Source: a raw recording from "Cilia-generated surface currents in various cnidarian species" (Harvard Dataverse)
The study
The authors filmed live cnidarians of many groups (corals, anemones, corallimorpharians, zoanthids, octocorals, hydrozoans, jellyfish and others) after applying a concentrated suspension of fluorescent beads, to trace any water movement along the body surface. There are usually three specimens or colonies per species, with no recorded treatments or controls.

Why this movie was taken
It is one of three Hydractinia recordings with 1-5 µm beads, part of the comparison across species. Hydractinia is a hydroid whose polyps rise from an encrusting mat (general knowledge). Single-view magnified colour video under red fluorescence lighting. Beads are bright dots, clumps or clouds, or discs when out of focus; glow enlarges them. Cilia are not labelled and no tissue stain is recorded; tints depend on the lighting. The round black border is the edge of the optics. 300 frames, 0.0667 s apart, cover 58.0-78.0 s of a 188 s video (every second frame, excerpt chosen for a steady view). Scale, orientation and time of bead application are not recorded. Beads can also move by sinking, leftover flow or the animal's movements, and can stick in mucus; whole-view shifts and focus changes can come from the camera or operator.

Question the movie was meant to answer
Do beads near the animal's surface move, and if so where, in which direction and how fast, and can this be told apart from other causes of movement?

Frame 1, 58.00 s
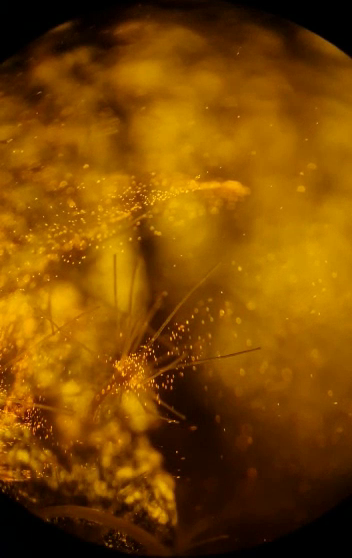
The animal is a *Hydractinia* colony, in which polyps rise from a shared mat. In hydroids generally, a feeding polyp is two cell layers around a gut. Its epitheliomuscular cells bend and shorten the body, and nematocytes in its thin tentacles catch prey for the mouth, which sits on a cone called the hypostome. Flagellated gastrodermal cells stir fluid inside the gut. Whether cilia on the outer epithelium also drive water is the question here, and the beads are tracers for that water.

One polyp, probably a feeding polyp, now holds its tentacles extended: long, straight, slender processes radiate in several directions from a compact head, so its muscles are not in a strong contraction. Beads crowd most densely over that head and thin out into the water between and beyond the tentacles. A second elongated body above, perhaps another polyp or a mucus-bound strand, has beads along it and a dense, glowing tip. Blurred tissue and mat lie behind.

The crowding could mean beads caught in mucus or on the surface, beads carried there by flow, or simply where the suspension settled. A single frame cannot separate these, and it shows no direction or speed. Beads moving relative to the tentacles and to each other would be the useful evidence.

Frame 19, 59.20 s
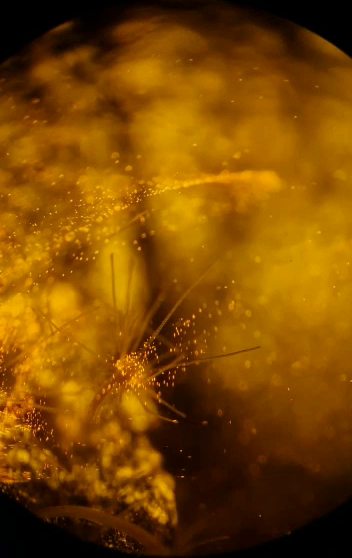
The water above the polyp is flowing outward from the colony, and it is carrying beads with it. The glowing tip advances steadily by roughly a quarter of a tentacle length in 1.2 s, while the strand behind it draws out thinner and longer. Separate beads in the neighbouring water drift the same way at various speeds. The feeding polyp's tentacles and the mat stay almost still, so neither a view shift nor polyp bending explains this. The "second elongated body" is therefore more likely a bead-laden plume or loose mucus strand than another polyp.

Flow is much weaker beside the polyp. Beads crowding its head largely keep their places, suggesting adhesion or slow water there, while some between and beyond the tentacles creep gradually upward and outward. The tentacles probably slow the water around them by drag. Faster motion away from this polyp does not point to its own epithelium as the pump; leftover flow from bead application could drive it, although ciliary currents elsewhere in the colony remain possible.

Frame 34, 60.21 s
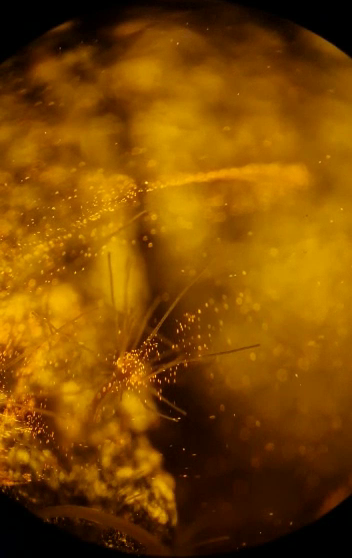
The current continues outward at about the same pace, carrying the plume's tip about another fifth of a tentacle length in 1 s. Beads on the colony side drift into its narrow tail, while its source end stays populated. This further supports a plume stretched by flow rather than a polyp, although a loose mucus strand would stretch similarly.

Speed falls off steeply toward the feeding polyp. Small beads just beyond its tentacles move up and outward at roughly a third of the plume's speed, and the group among the tentacles at only about a seventh. The densest beads on the head stay with it, so many are probably adhering. The gradient fits water slowed by drag on the polyp. A strong local ciliary pump would instead tend to produce fast flow close to its epithelium, but the source of the current remains unknown.

In the last quarter second the polyp itself stirs. Its head, almost motionless until about 59.9 s, begins to lift away from the mat while the mat holds still. The start is abrupt and the plume does not change pace with it, so the polyp is probably moving its own stalk.

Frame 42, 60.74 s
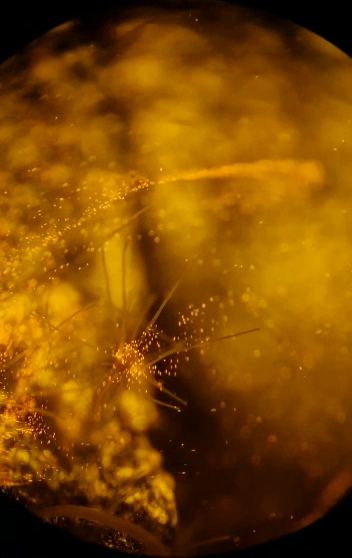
The feeding polyp is lifting itself, and it drags the surrounding water along. Its head rises away from the mat by about 7% of a tentacle length in 0.53 s, fastest at some 15% of a tentacle length per second. The outward tentacle's tip rises nearly twice as far, so the crown is also tilting, while the mat stays still. The low, curved stalk moves most near the head and hardly at all at its base, as if straightening or lengthening. Stalk epitheliomuscular cells relaxing or contracting could drive this, aided by elastic mesoglea.

Free water cannot simply be pushing the polyp, because the head outruns nearly all the free beads around it. Their upward speed jumps with the head's, strongly among the tentacles, about half as much at one tentacle length and hardly at all in the distant plume. Beads beside the mat edge stop drifting outward and are drawn up and colonyward behind the polyp. Viscous coupling explains that pattern; in Hydra, too, an envelope of water follows the moving body (PMC10396340).

The oblique tentacle looks shorter, but its tip may have tilted out of focus. Beads on the head and in the tentacle cluster travel with the polyp, which strengthens the case for adhesion or dragged water and makes them poor evidence of ciliary flow. The plume tip keeps its outward pace.

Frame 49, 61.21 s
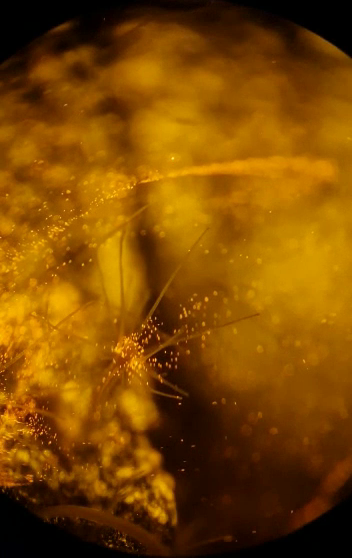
The feeding polyp keeps rising away from the mat and tilting toward the plume, already a little more slowly. Its head lifts about 5-6% of a tentacle length in 0.47 s, the lower tips slightly more and the outward tip about twice as far, while the mat stays still. Translation of the head and rotation of the crown are thus happening together, as a straightening or lengthening stalk would produce. The head still moves faster than free beads beside the mat edge and just beyond the crown, so passing water is unlikely to be the motor.

The oblique tentacle regains its full visible length within about 0.3 s. Its distal half first appears as a faint continuation of the sharp part, then sharpens, so it was mostly tilted out of focus; its earlier colonyward swing is therefore uncertain.

Beads on the head and among the tentacles again move largely with the polyp, and beads beside the mat edge rise about half as fast as the head, probably towed by it. None of this is a clear sign of ciliary transport. In the stream above, loosely grouped beads at the plume's source align into its narrowing tail while the tip keeps its pace, so that water, or mucus within it, is still being stretched outward by an unidentified source.

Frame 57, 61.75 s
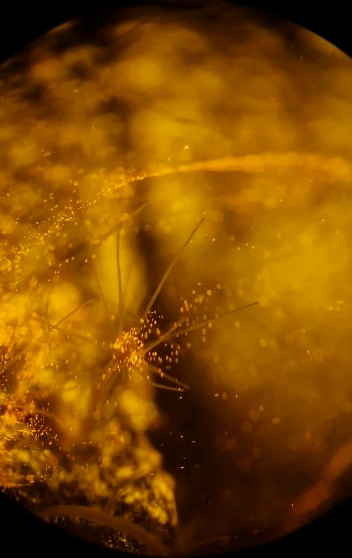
The feeding polyp is still rising and tilting, but its movement is decaying, while the water farther out holds a steady stream. The head lifts about 4% of a tentacle length in 0.54 s and the outward tip about 9%, over a still mat. The head has slowed to roughly half its peak speed, whereas distant open-water beads have not slowed. A motion that starts abruptly and then fades while the far stream continues fits a stalk approaching a new posture, through muscle and elastic mesoglea working against water drag, better than tentacles swept by that stream.

Beads beside the mat edge slow together with the polyp, so part of their rise was probably water it towed. They still advance least, open-water beads just beyond the crown somewhat more and distant ones about two to three times as far. That gradient fits drag along the colony surface added to a passing current, and gives no sign of a strong ciliary pump there. A bead beside the plume moves faster still, outward and upward, and the plume's tip is leaving or has left the view. The driver of this stream, perhaps leftover flow, remains unidentified.

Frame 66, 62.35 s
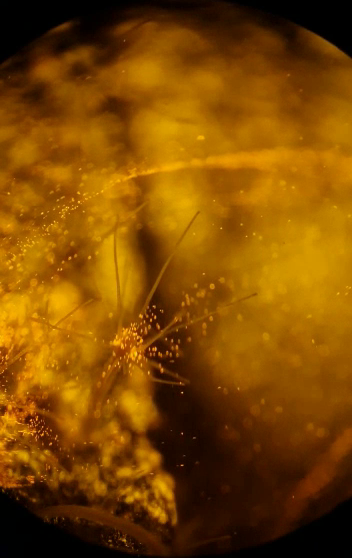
The feeding polyp's rise and turn continue to slow while the stream passes it. Its head lifts about 3% of a tentacle length in 0.6 s and the outward tip about 7%; the oblique tip climbs while edging colonyward, and the mat holds still. A head that lifts while its crown tilts explains all of these movements together. The stalk is probably still straightening or lengthening; the colonyward drift of the oblique tip, against the outward part of the flow, also speaks against simple sweeping.

Free beads beyond the lower tentacles rise mainly toward the plume, whereas a bead beside the plume goes faster and more outward. Beads closest to the mat edge rise about 2% of a tentacle length, roughly half as far as those in nearby open water and a quarter as far as distant ones. Their speed keeps falling with the polyp's. Water beside the colony therefore carries both a slowed outer stream and the fading tow of the polyp, with no sign of a local ciliary pump. Beads in the crown mostly move with it.

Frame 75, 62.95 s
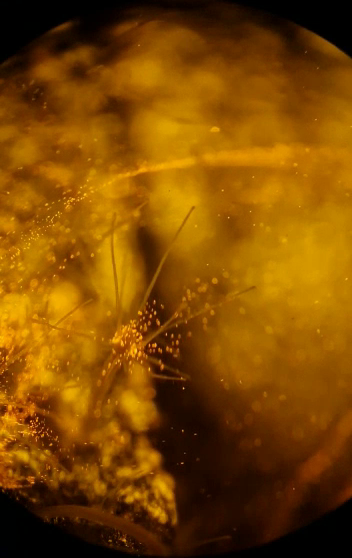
The stream keeps flowing past the feeding polyp, whose rise and tilt go on more gently. Its head lifts about 2% of a tentacle length in 0.6 s and the outward tip about 5%, while the oblique tip still edges colonyward and the mat stays still. The movement fades smoothly although the outer water does not slow, so it looks like a posture settling, with muscle tone and elastic mesoglea acting against drag.

Free beads now give a clearer profile: those beside the mat edge rise about two fifths as far as beads in nearby open water and a quarter as far as distant ones, and a fleck above the plume moves fast upward and outward. Such shear is expected where a surface slows passing water, and offers no sign of ciliary driving there.

The outer crown beads rise with the tentacles but drift slightly outward instead of colonyward, so some are probably loosely held or free, rather than stuck as those on the head appear to be.

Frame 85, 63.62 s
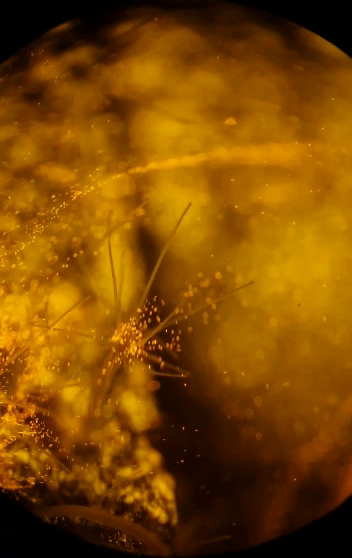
The stream still passes the feeding polyp, whose rise and tilt are fading. Its head lifts only about 2% of a tentacle length in 0.67 s and the outward tip about 4%, the oblique and upright tips edge colonyward, and the mat is still. The slowdown has followed one smooth decay since the abrupt start. Elastic mesoglea and muscle relaxing against viscous drag could give such a decay, though controlled muscle shortening cannot be excluded.

Beads around the outer crown again slip slightly outward past the tentacle beside them. This repeat strengthens the view that some are free in slow water, whereas those on the head stay with it.

Beads close to the mat edge move about a third as far as those in nearby open water and a fifth as far as distant ones, so shear persists without sign of a surface pump. Beads feeding the plume's tail advance more slowly than the fleck above its broader part. This difference fits water that speeds up away from the colony and stretches the plume; the driver remains unidentified.

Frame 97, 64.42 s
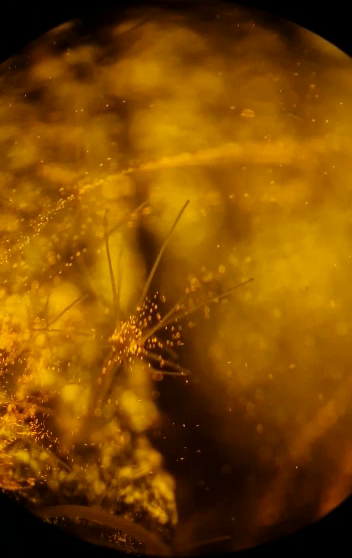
The feeding polyp's rise and turn are fading while the stream keeps going. The head lifts only about 1% of a tentacle length in 0.8 s and the outward tentacle's tip about 2%, continuing the smooth slowdown of the last few notes, and the oblique and upright tips edge slightly colonyward. The fleck above the plume meanwhile travels at a steady pace. Because the outer water did not weaken with the polyp, the ending looks like the polyp's own movement reaching its new posture, held by mesoglea and muscle; balance with drag may contribute.

Beads in open water show a graded profile: the row beside the mat edge rises least and, even within that row, the outermost bead rises most; farther out, beads rise several times as far. This smooth shear again points to a surface that slows passing water. It remains after the polyp has nearly stopped, so this slow rise is no longer mainly its tow.

Beads around the outer crown slip outward past the colonyward-moving oblique tentacle, so they remain probably free. At the plume's source, scattered beads continue to line up into its narrow tail, consistent with stretching. The driver is still unidentified.

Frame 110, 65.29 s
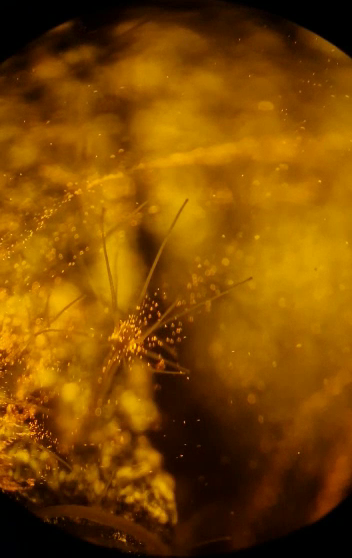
The feeding polyp has almost stopped moving, yet water keeps moving past it. Its head and outward tentacle tip each rise by only about 1% of a tentacle length in 0.87 s, the oblique tip still edges colonyward, and the mat is still. Free beads in open water and the fleck above the plume meanwhile travel steadily. The raised posture is therefore being held in the stream, by elastic mesoglea, steady muscle tone or both.

Slip around the crown is now easier to see. A bead just below a lower tentacle tip rises toward it, and a blurred bead or clump climbs past the lower tentacles themselves, suggesting that some water passes through or around the crown; the single view cannot say whether it runs between them, in front or behind.

Bead rise increases smoothly from the mat edge to far open water by at least fourfold, again fitting a surface that slows a passing stream. No fast layer appears beside visible epithelium, but the driver remains unidentified.

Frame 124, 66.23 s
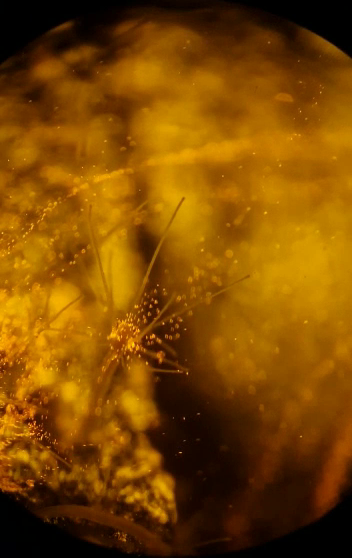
One tentacle now swings strongly on its own while the whole feeding polyp begins to ease toward the colony. The upright tentacle nearest the colony starts slowly, then swings steadily colonyward, its tip covering roughly 11-13% of its length in 0.94 s. The head slides the same way by about 2% of a tentacle length, as do the oblique and outward tips, and the mat stays still. Most free beads beside the upright tentacle drift slowly outward or barely move, so the water seen there is not carrying it. One-sided contraction of that tentacle's epitheliomuscular cells is therefore the likeliest cause, with slight stalk bending beneath; tilt in depth, or flow at another depth, could still contribute.

The stream itself continues. The blurred clump below the head keeps climbing past nearly still lower tentacles, so it is not simply riding with the polyp. Bead rise still grows from the mat edge to open water, and beads feeding the plume line up more narrowly. Water is therefore still being sheared and stretched, with no visible surface pump; the driver remains unidentified.

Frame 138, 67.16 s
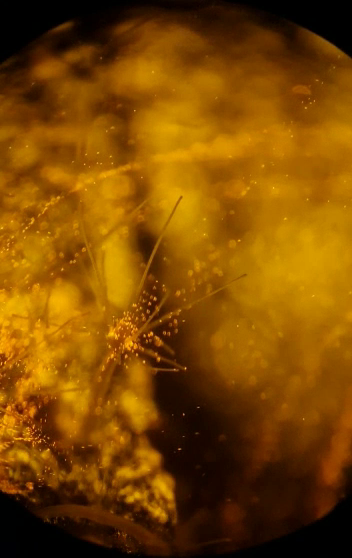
The feeding polyp keeps bending toward the colony while the stream continues. The upright tentacle nearest the colony swings another 9-10% of its length colonyward, its distal part fading as it probably tilts in depth. A slender process on the colony side, this polyp's or a neighbour's, also lies flatter than before. The head slides about 2% of a tentacle length toward the colony, and the outward tentacle's tip retreats about 3%, so much of that retreat is the whole polyp shifting rather than a tentacle shortening. The mat is still.

Free beads around the crown and beside the upright tentacle are nearly stationary along this direction, so the polyp moves colonyward ahead of its visible water. Contraction of epitheliomuscular cells on one side of the stalk, and in the upright tentacle, is therefore likely, though flow at another depth cannot be excluded.

The fleck above the plume still travels outward, and beads in far open water rise about four to five times as far as those beside the mat edge. The polyp's small movements have not visibly altered the outer sheared flow, whose driver remains unidentified.

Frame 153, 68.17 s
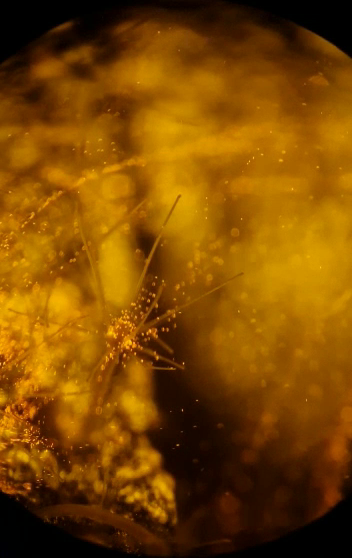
The feeding polyp's small colonyward movement continues, more weakly. The upright tentacle nearest the colony swings only about another 4% of its length, slower than before, and is sharper again, probably because it has tilted back in depth. The head shifts about 1% of a tentacle length and the outward tip about 2-3%, while the mat stays still.

The beads beside the mat edge also edge slightly colonyward as they rise, whereas beads in far open water rise about four times as far and drift slightly outward. Beads around the outer crown and the upright tentacle still show almost no colonyward drift. The inner water is thus only beginning to veer the way the polyp has already moved, so it is unlikely to have carried the tentacles there; weak bending by epitheliomuscular cells remains the better explanation, with flow at other depths unseen.

The fleck above the plume still travels outward at a similar pace. The inner water remains the slowest, again giving no sign of a strong surface pump.

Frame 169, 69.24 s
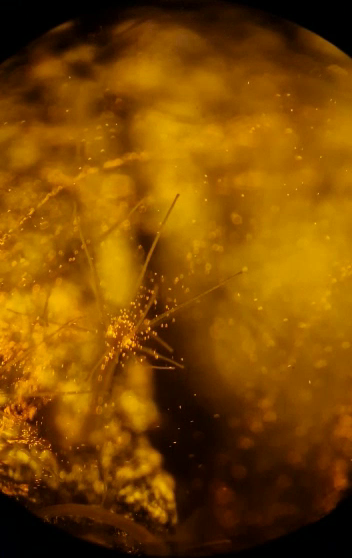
The feeding polyp's colonyward movement has nearly stopped, while the stream continues. The outward tentacle's tip no longer retreats and the oblique and upright tips edge only a few percent of their lengths. The exception is a short tentacle near the crown's centre, foreshortened in this view, whose tip shifts colonyward by perhaps a tenth of its visible length. Local epitheliomuscular contraction could tilt it, but so could water.

Beads beside the mat edge again edge colonyward as they rise, and so do blurred beads somewhat farther out, whereas a sharp bead in far open water rises three to six times as far and drifts outward. This repeat makes it likelier that the slow inner water veers toward the colony, a route for passively carrying tentacles that way.

At the plume's source, scattered beads have joined the narrow tail, which now extends farther back over the colony, so stretching continues. The slowest water still lies nearest the mat, with no sign of a strong ciliary pump there.

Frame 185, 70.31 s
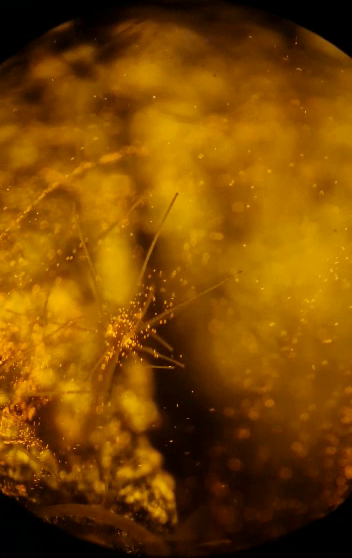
The inner water now clearly veers toward the colony while the feeding polyp almost holds its posture. The head and the outward tentacle's tip shift by less than about 1% of a tentacle length in 1.07 s, although the outward tentacle's distal part fades, probably tilting in depth. The short central tentacle tilts perhaps another tenth of its visible length colonyward. Slow water could carry it, and weak local muscle bending remains possible.

Beads beside the mat edge now move colonyward about twice as far as they rise, and beads around the crown and the upright tentacle drift colonyward as well. Distant open-water beads rise some ten times as far as the edge beads and drift outward. Water therefore appears to diverge as well as shear, with no fast layer at visible epithelium.

The bead strand above the colony has stopped advancing. Its dense part rises and already backs colonyward by about 2-3% of a tentacle length while its tail narrows. Outward stretching has thus weakened here, which could reflect a decaying or shifting current; its driver remains unidentified.

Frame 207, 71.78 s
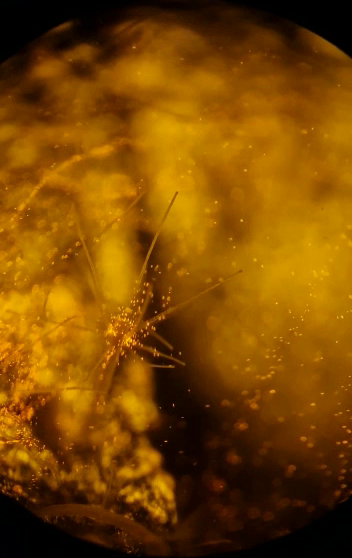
The water around the colony is separating into two diverging streams while the feeding polyp holds its posture. Over 1.47 s the outward, upright and lower tentacle tips move by no more than about 1-2% of a tentacle length, so polyp muscle is not driving the change.

Beads beside the mat edge now creep colonyward more than they rise, whereas those in far open water rise several times as far and drift clearly outward. Many of these outer beads sharpen from discs into dots while the polyp and mat keep their focus, so the stream probably also carries them in depth.

The bead strand has stopped advancing outward. Its dense part rises and backs slightly toward the colony as its tail blurs, so the weakening noted earlier has become a small reversal.

Slow inflow over the mat could reflect recirculation as leftover flow decays, or weak ciliary suction within the colony. Because the fastest water remains far from visible epithelium, recirculation seems likelier, but this view cannot decide.

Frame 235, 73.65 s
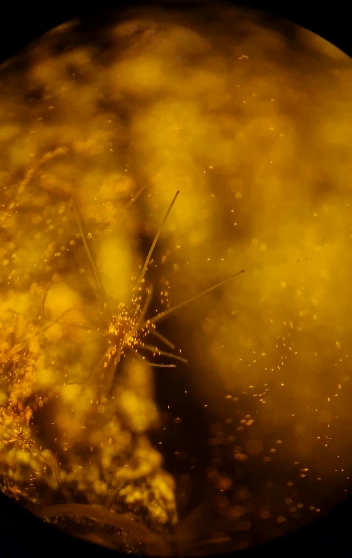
The colonyward flow has become clear above the feeding polyp, so the strand's earlier small reversal is now a sustained retreat. Its dense part backs steadily over the colony by roughly 10-12% of a tentacle length in 1.87 s while still rising slightly, and its leading end breaks into looser patches. Blurred beads around the upright tentacles drift the same way at about half that pace.

Water, not the polyp, is moving them: the outward tentacle's tip shifts only about 2% of a tentacle length in the opposite, outward direction, the other tips and head less, and the mat stays still. That small shift could be weak muscle activity or outward water beyond the crown.

Beads beside the mat edge also creep colonyward and have stopped rising. Beads in open water have turned: they now travel more outward than upward. The return flow therefore spans the edge and the water above the crown, while the outer stream leaves the colony. The return flow's greater speed at the strand than beside the tentacles or mat favours large-scale recirculation over suction by visible epithelium, although cilia deeper in the colony cannot be excluded.

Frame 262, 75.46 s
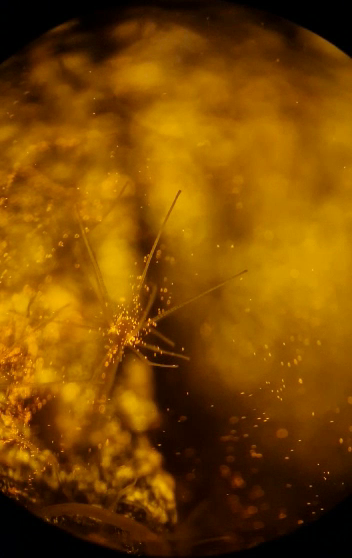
The divergence in the water has sharpened, with the feeding polyp standing near the divide. Beads in open water, which had been turning outward, now travel almost purely outward by about 11-16% of a tentacle length in 1.8 s, faster with distance. The strand above the colony keeps retreating, blurs and breaks up. Blurred slender processes on the colony side, probably other tentacles at different depths, also swing colonyward, perhaps carried by that return flow.

The crown's outward tip shifts about 2% of a tentacle length outward with nearby water while the head moves less and the mat stays still, so passive carriage is plausible, though weak muscle action could look alike.

Beads beside the mat edge have stopped creeping colonyward and nearly stand still, and outward travel grows with distance from them. That weakens the idea of ciliary inflow along this edge. Several outer beads blur again, so water is probably also moving in depth and could feed both streams. Large-scale recirculation remains likelier than a surface pump, but its driver is unidentified.

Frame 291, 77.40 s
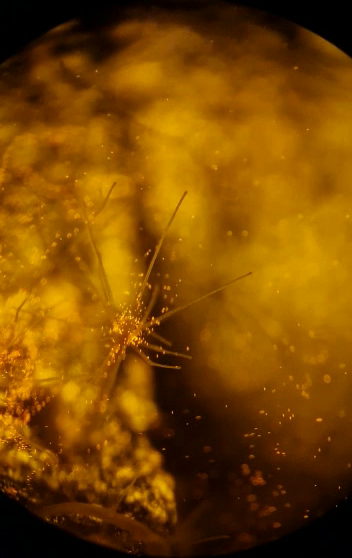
The outward stream now reaches the colony margin. Beads beside the mat edge, nearly stationary before, creep outward by about 3-7% of a tentacle length in 1.94 s, while those in open water steadily cover about 17-22%. This smooth shear still looks like water slowed by a surface and gives no sign of a fast ciliary layer there.

The feeding polyp's crown shifts outward with this water: its outward tip moves about 3-4% of a tentacle length and the head about 1-2%, over a still mat. Passive carriage is likely, although slow stalk bending could add to it.

A slender process above the crown swings colonyward by about a tenth of a tentacle length, mostly early, then slows as its tip sharpens. Return flow probably tilts it, but epitheliomuscular contraction could look similar.

One large open-water disc shrinks to a dot while higher beads spread into discs, so water is also crossing the focal plane. That depth movement supports three-dimensional recirculation, but the driver remains unidentified.

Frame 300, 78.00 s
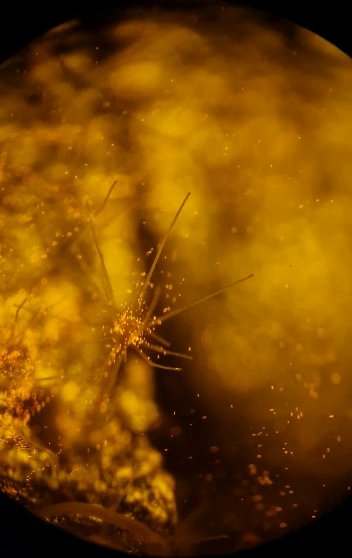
The outward stream persists at about the same pace, and the feeding polyp keeps yielding gently to it. Its oblique tip shifts outward by about 2-3% of a tentacle length in 0.6 s, the outward tip and head slightly less and the lower tips hardly at all, while the mat stays still. This again fits flexible tentacles carried by water, although weak stalk bending cannot be excluded. The process above the crown has stopped swinging colonyward, and blurred beads on that side barely shift, so the return flow there appears to have ended.

Beads beside the mat edge travel outward about 2-3% of a tentacle length, a little faster than before, those just beyond about 4% and those in far open water 6-7%. Apart from the polyp's own rise at about 60-61 s, when it dragged nearby water with it, the fastest water has stayed away from visible epithelium while directions changed. Passing, recirculating water, perhaps left over from bead application, explains this better than a strong surface ciliary pump; weak, hidden or out-of-focus ciliary currents remain untested.

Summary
A *Hydractinia* feeding polyp holds its thin tentacles spread in moving water over a still mat. From 58 s, water streamed past the colony and drew a bead-laden plume or mucus strand outward by about a fifth of a tentacle length per second. At 59.9 s the polyp abruptly began to rise: its head, until then almost motionless, reached about 15% of a tentacle length per second by 60.3 s, then slowed smoothly with a time constant of about 1.5 s. It ended about a third of a tentacle length farther from the mat, with the crown tilted. The head outran nearly all the free beads around it, and the distant stream did not change with it, so stalk straightening or extension is likelier than passive sweeping.

At 65.3-68.2 s the head eased colonyward by about 4% of a tentacle length and one upright tentacle swung much farther, before the water around them turned that way. From about 69 s the water diverged: the strand stalled and retreated over the colony (to 75.5 s), while open water turned outward. By 78 s the return flow had ended and the crown yielded slightly outward.

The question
This movie answers the question partly. Beads near the animal do move. Those beside the mat edge drifted slowly outward (58-59.9 s), were pulled up and colonyward as the polyp rose (60-61 s), rose slowly, crept colonyward (68.2-73.7 s), paused (75.5 s), then crept outward. At 78 s, travel over 0.6 s graded from 2-3% of a tentacle length at the edge to 6-7% in far open water. Beads on the head travelled with the polyp.

Two causes can be separated from ciliary driving. The polyp's own rise towed nearby water: the jump in bead speed matched the head's close by, fell by more than half at about one tentacle length and vanished in the distant plume. *Hydra*, which is described as lacking ciliary appendages for driving flow, likewise moves within an envelope of dragged water (PMC10396340). Otherwise the slowest water lay at the surface and directions changed, which fits passing, recirculating flow better than strong ciliary pumping. Still tissue rules out view shift, and changing directions make sinking alone insufficient. The stream's source is unknown, and weak or hidden ciliary currents remain possible, without a control or scale.

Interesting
1. The polyp's rise began within about 0.3 s, decayed smoothly and dragged a shell of water about one tentacle length wide. Polyp posture changes may renew the water near the colony surface without surface cilia. Confident of the rise and the tow in this view, moderately confident that the stalk drove it; a local impulse at another depth is not excluded. A polyp in specimen #1 also shifted abruptly over a still mat. Test: record stalk length and flow from two views in still water, with and without a muscle relaxant.

2. Beads persisted on the head for 20 s while the loose group among the outer tentacles thinned. The mouth region may hold particles in mucus or by adhesion. Moderately confident of retention, unsure of its cause. Test: label mucus, compare bead coatings, and rinse under controlled flow.

3. One upright tentacle swung colonyward at 65.3-67.2 s, far more than its neighbours, while most free beads beside it showed little colonyward drift. Tentacles may contract independently, perhaps in response to bead contact. Moderate confidence, because tilt in depth could look similar. Test: image calcium in epitheliomuscular cells, while measuring flow in three dimensions.

